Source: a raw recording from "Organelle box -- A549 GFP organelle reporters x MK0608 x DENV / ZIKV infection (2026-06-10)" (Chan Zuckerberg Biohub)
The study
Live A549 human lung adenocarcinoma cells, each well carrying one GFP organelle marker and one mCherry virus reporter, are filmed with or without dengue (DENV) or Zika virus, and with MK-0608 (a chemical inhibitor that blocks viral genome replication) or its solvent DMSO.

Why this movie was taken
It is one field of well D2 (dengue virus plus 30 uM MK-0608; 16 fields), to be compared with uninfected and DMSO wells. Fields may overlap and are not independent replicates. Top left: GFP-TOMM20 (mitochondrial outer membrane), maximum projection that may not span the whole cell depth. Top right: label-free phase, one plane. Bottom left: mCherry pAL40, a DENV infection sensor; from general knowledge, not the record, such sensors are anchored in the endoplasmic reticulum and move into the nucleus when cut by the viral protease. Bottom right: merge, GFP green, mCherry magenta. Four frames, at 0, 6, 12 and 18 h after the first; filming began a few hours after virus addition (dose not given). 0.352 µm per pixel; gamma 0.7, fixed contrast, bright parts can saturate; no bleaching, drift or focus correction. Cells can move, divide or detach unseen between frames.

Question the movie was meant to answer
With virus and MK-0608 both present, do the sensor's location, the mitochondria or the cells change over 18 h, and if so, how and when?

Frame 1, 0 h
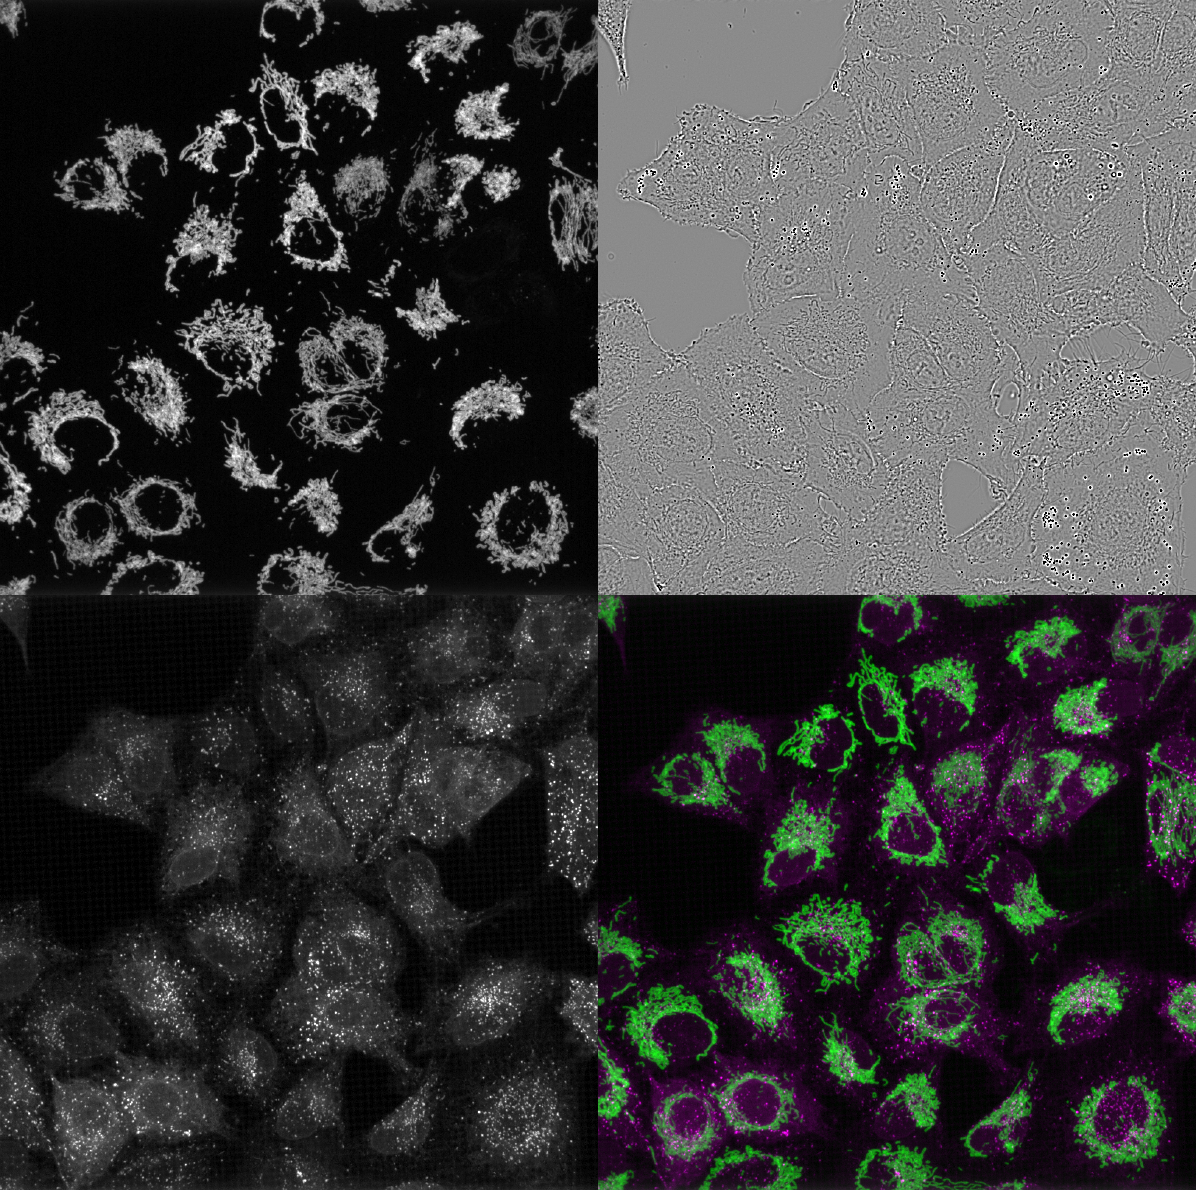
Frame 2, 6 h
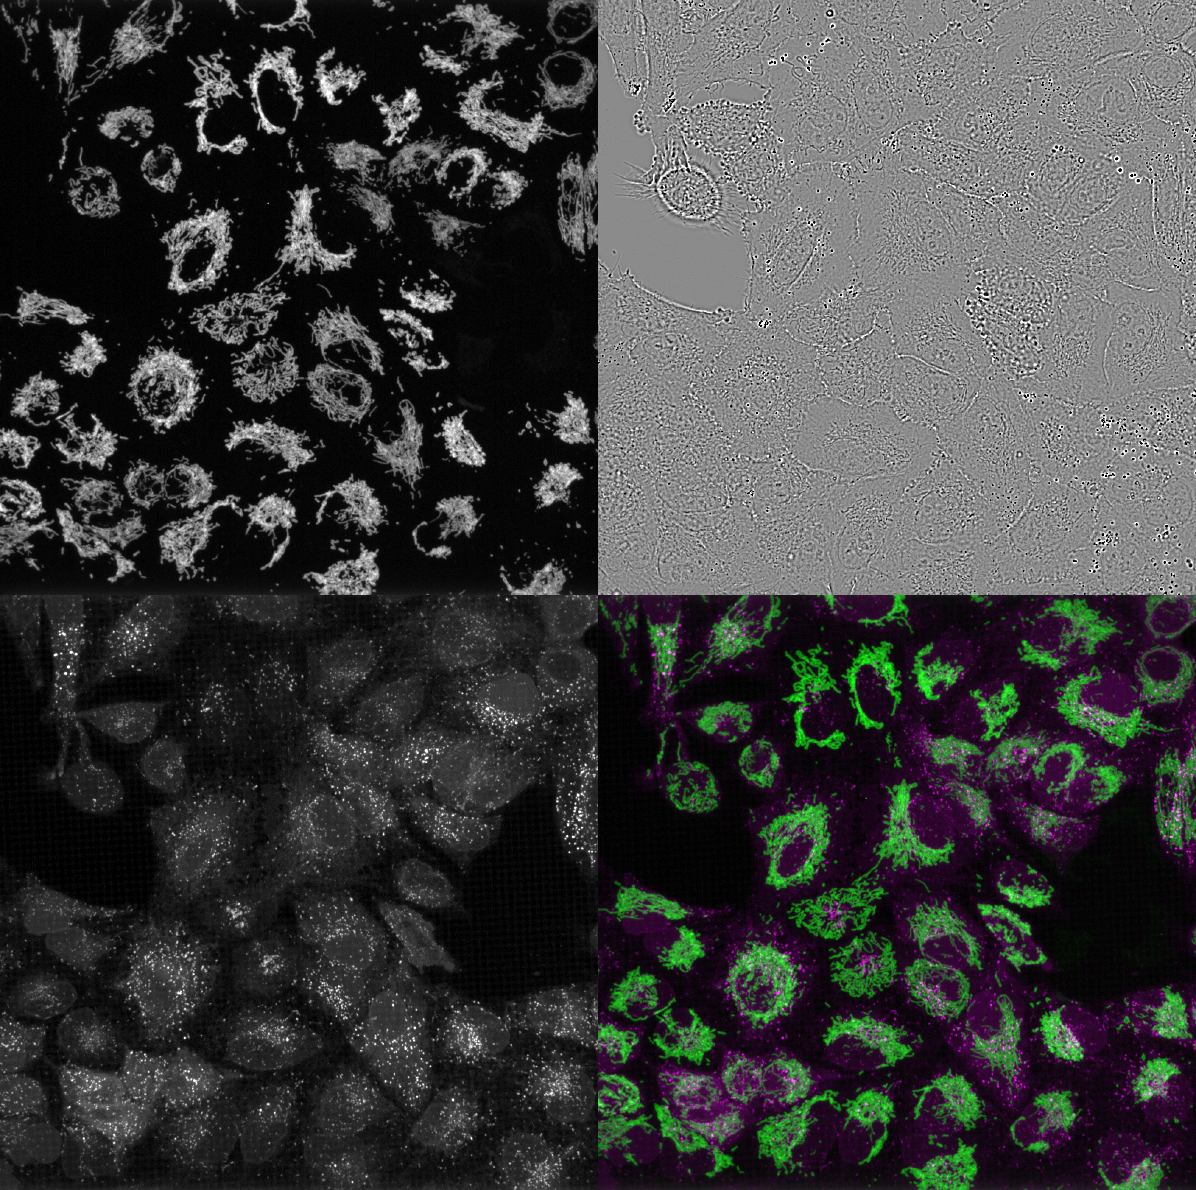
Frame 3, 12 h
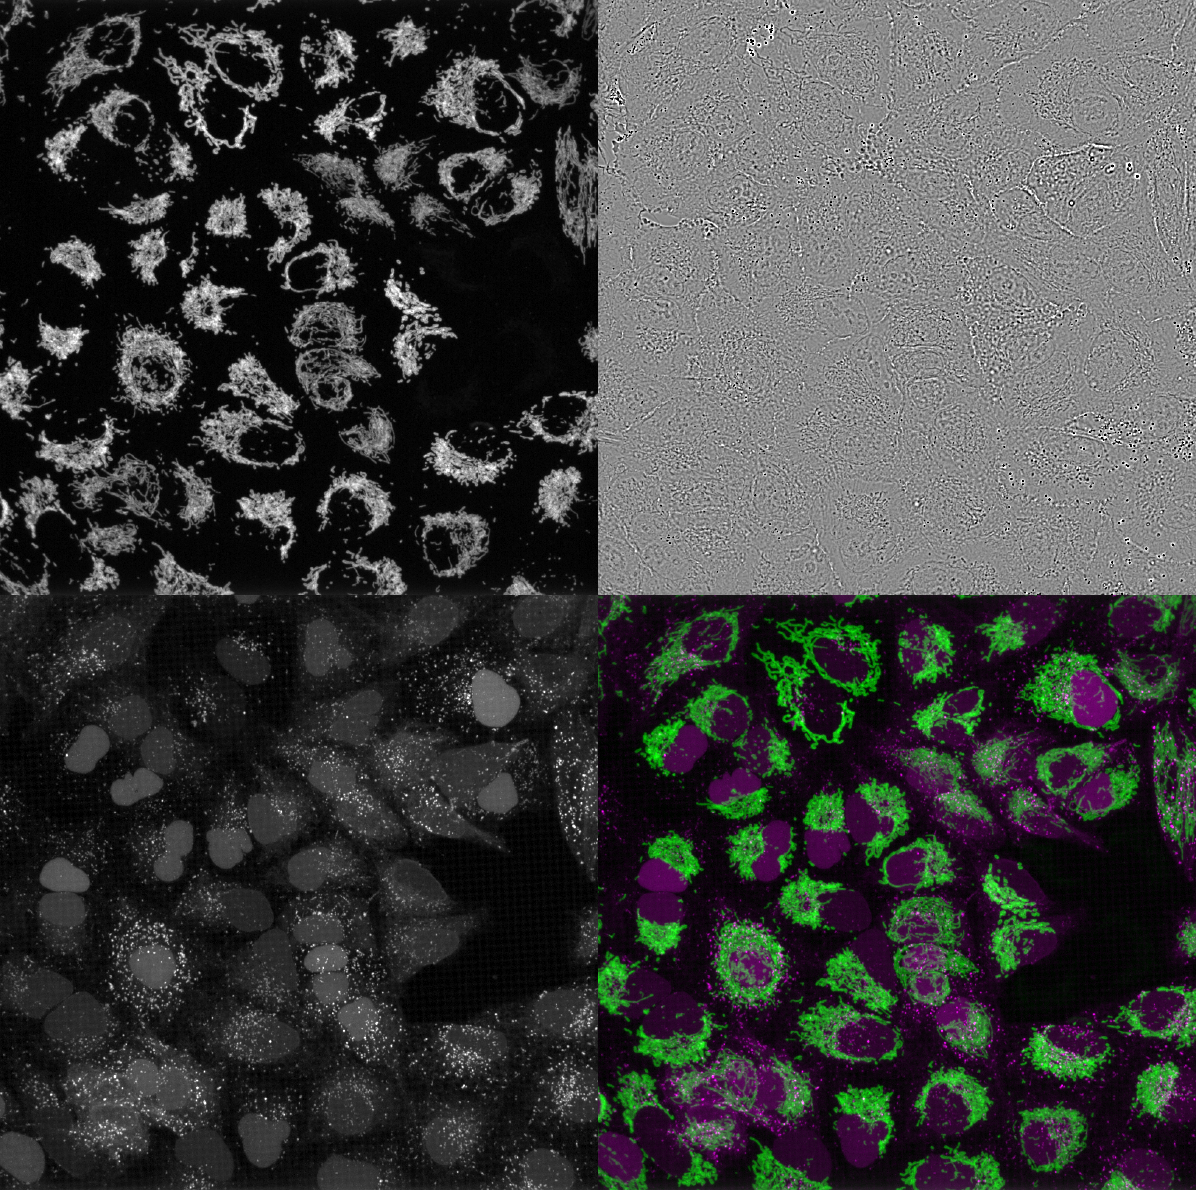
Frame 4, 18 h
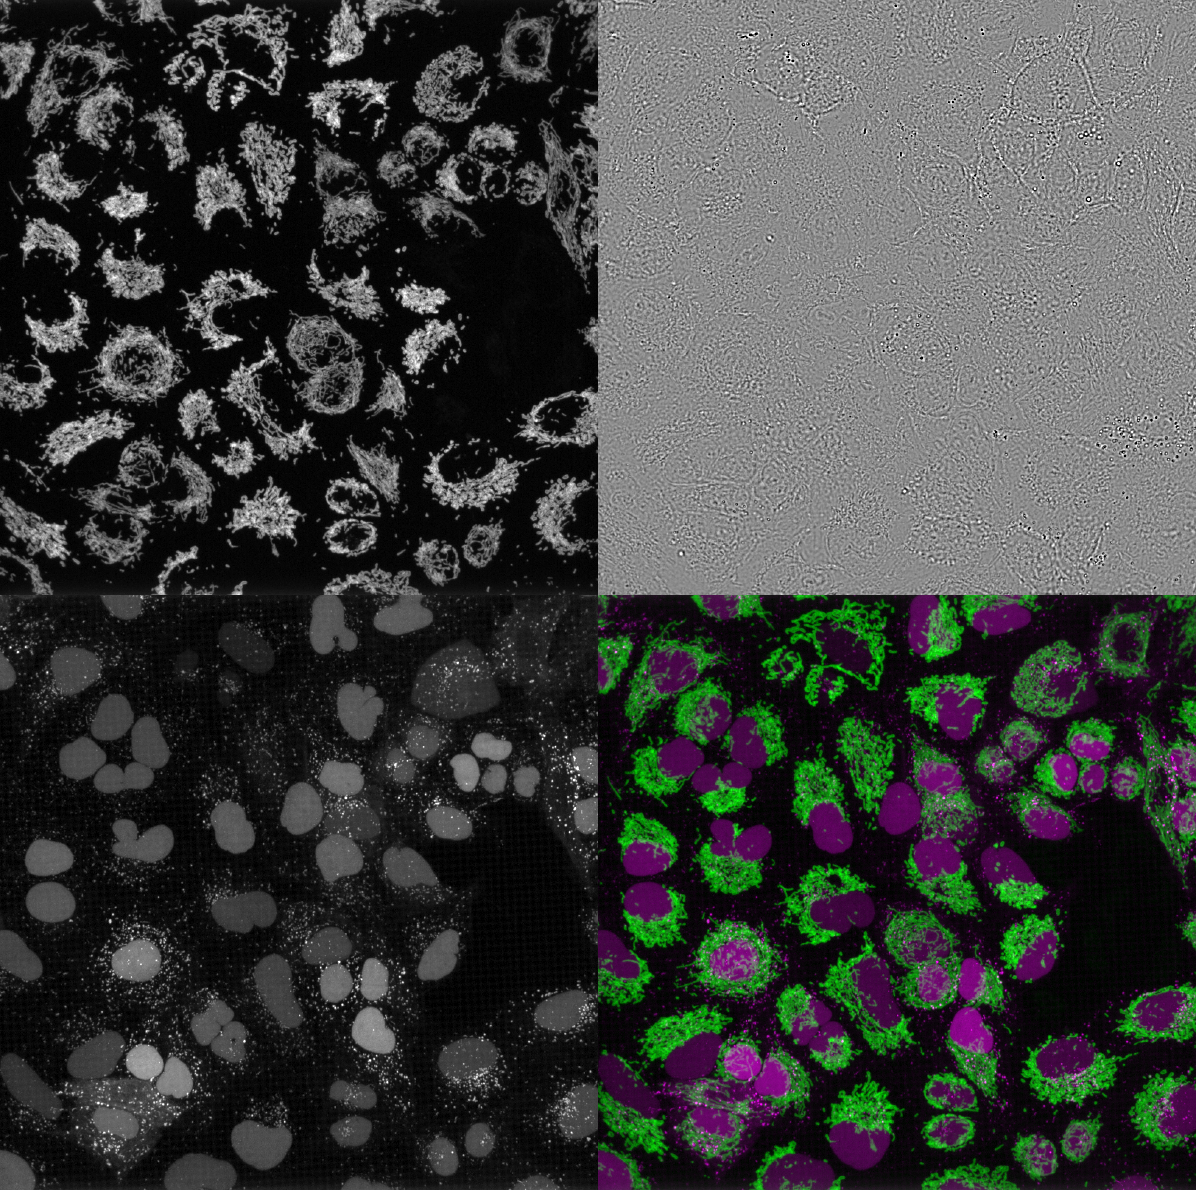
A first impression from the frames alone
MK-0608 appears to shift sensor conversion later without lowering the final fraction of converted cells. Seen: nuclei fill in a few cells at 6 h, many at 12 h and nearly all expressing cells at 18 h (automated counts in the notes: about 2, 5, 26, 55). The notes report infected DMSO fields near completion at 12 h and uninfected fields negative throughout. A strong replication block might be expected to leave a persistent unconverted fraction; here the endpoint looks almost the same, only later. Inference: sensor cleavage is effectively irreversible, so the reporter integrates protease over time and saturates even at low protease. A large drop in genome number could then look like a delay of about 6 h. Incomplete block, drug loss, resistant genomes or protease from incoming genomes would also fit.

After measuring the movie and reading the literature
Antiviral delays, and partly lowers, dengue sensor switching
In dengue-exposed cells given the replication blocker MK-0608, the infection sensor moves into the nucleus at least about six hours later than in solvent-treated cells, and at the last frame 130 of 158 scored nuclei have switched against 87 of 93 without the drug, with the count still rising.

What cannot be tested here comes first: there is no viral RNA, NS3, dose series, replicate well or later frame. Cause and final plateau are therefore inference.

Cells carrying the dengue sensor begin with it on membranes and puncta. In the MK-0608 field under test few nuclei are filled at 6 h, many partly at 12 h and nearly all at 18 h. In both DMSO fields most are filled at 6 h and almost all at 12 h. The one uninfected, drug-treated field opened does not convert.

Scoring hand-marked nuclei against mitochondria-covered cytoplasm, drug-treated fields reach 66/125 at 12 h and 130/158 at 18 h; DMSO fields reach 71/79 and 87/93; the uninfected control gives 0/19. A looser ring gives 87/125 and 138/158 against 77/79 and 89/93. The delay survives both scores in three of three drug fields, all from one well.

The claim of an unchanged endpoint does not. D2_6 ends at 50/53, but D2_0 at 39/49 and D2_4 at 41/56, the last with about 14 visibly unconverted cells. Conversion is also shallower (median ratio 5.1 against 12.6) and still rising, so the final fraction is unknown. An exact 6 h shift fails to overlay the curves.

Against my scoring: early ratios are inflated where rings meet gaps, some DMSO cells unconverted by eye scored as converted, marking was unblinded and a few edge cells were missed. These move endpoints by several percent, about the size of the D2_6-DMSO difference, but not the 12 h gap.

The likeliest cause is partial polymerase inhibition: cited flavivirus EC50 values are 5-15 uM and a similar sensor follows MOI and NS3. The main rival is less virus per cell in the denser drug well; local density correlates negatively with conversion in three of ten infected frames tested.

Could processing do this? The mCherry projection is not specified. Projection can lay cytoplasm over nuclei and raise apparent nuclear signal, but it cannot empty the cytoplasm, and both arms share it. Gamma was inverted; saturated pixels are 0.6% or fewer; total red signal does not fade steadily; frames are not duplicated. Six-hour sampling and the selected fields limit timing and fractions.

The nearest paper opened, PMC5697845, already shows a related nucleoside lowering a dengue protease-translocation readout in bulk. What remains is coarse per-cell timing for MK-0608, as expected of a partial inhibitor.

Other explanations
1. Fewer virus particles per cell, or staggered entry, in well D2 (about 20%, raised after the check). For: GFP coverage at 0 h 0.31-0.36 in drug against 0.24-0.28 in DMSO; local density correlates negatively with R in D2_4 18 h (rho -0.40), D2_0 12 h (-0.48) and C2_4 18 h (-0.33). Against: no such relation in the other seven infected frames tested, and some of it may be ring contamination by neighbours. Needs replicate wells and known dose; cannot be run.
2. Protease translated from incoming genomes (about 7%). For: independent of the polymerase, and could slowly trip an accumulating sensor. Against: by eye nearly all conversion under drug comes after 6 h of filming, late for input-only translation. My earlier phrase that conversion 'accelerates' is withdrawn: 6 h ratios are unreliable. Needs a polymerase-dead genome.
3. Drug decay, late addition or resistant genomes (about 5%). Untested; resistance in most cells within 18 h is implausible.
4. Non-specific drug effect on sensor synthesis or nuclear import (about 2%). Sensor is present in uninfected+drug cells, but uninfected DMSO was not opened and import was not tested.
5. Artefact (about 1%). See full report for projection, bleaching and scaling.

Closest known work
Nearest: PMC5697845 (opened, passages read). Same: a DENV protease-triggered sensor whose reporter moves to the nucleus, with the related nucleoside 2'-C-methyladenosine; signal falls with dose 24 h after infection at MOI 5, in agreement with virus yield. Differs: bulk OD endpoint, BHK-21-based cells, no single-cell timing.
PMC9640912 (opened, passages read). Same: ER-anchored NLS reporter in live DENV infection; onset about 8 h, half-maximum about 14 h after infection. Differs: no antiviral arm in the passages read.
PMC4862633 (opened, passages read). Same drug, against Zika; cites flavivirus EC50 5-15 uM and a time-of-addition result. Differs: no reporter, no single-cell timing.
PMC11271582 (abstract only, a check, not opened): DENV NS4B inhibitor, different target.
Left as new: only a coarse per-cell timing of conversion under MK-0608 in A549, from one well.

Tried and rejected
Automatic local-threshold nucleus counter: 15-28 false positives per uninfected frame and missed bright nuclei; a first version crashed. Ring ratios at 0 and 6 h in sparse fields: inflated by cell-free gaps. Exact 6 h shift: with the looser ring, drug 12 h (87/125, median 2.8) is below DMSO 6 h (56/66, 4.8), and drug 18 h (138/158, 7.5) below DMSO 12 h (77/79, 13.0), so the curves do not overlay; DMSO 6 h was not rescored with the stricter ring. Unchanged endpoint: rejected on the stricter score. Single-cell poliovirus work with 2'-C-methyl nucleosides, a lead from memory, was not found.

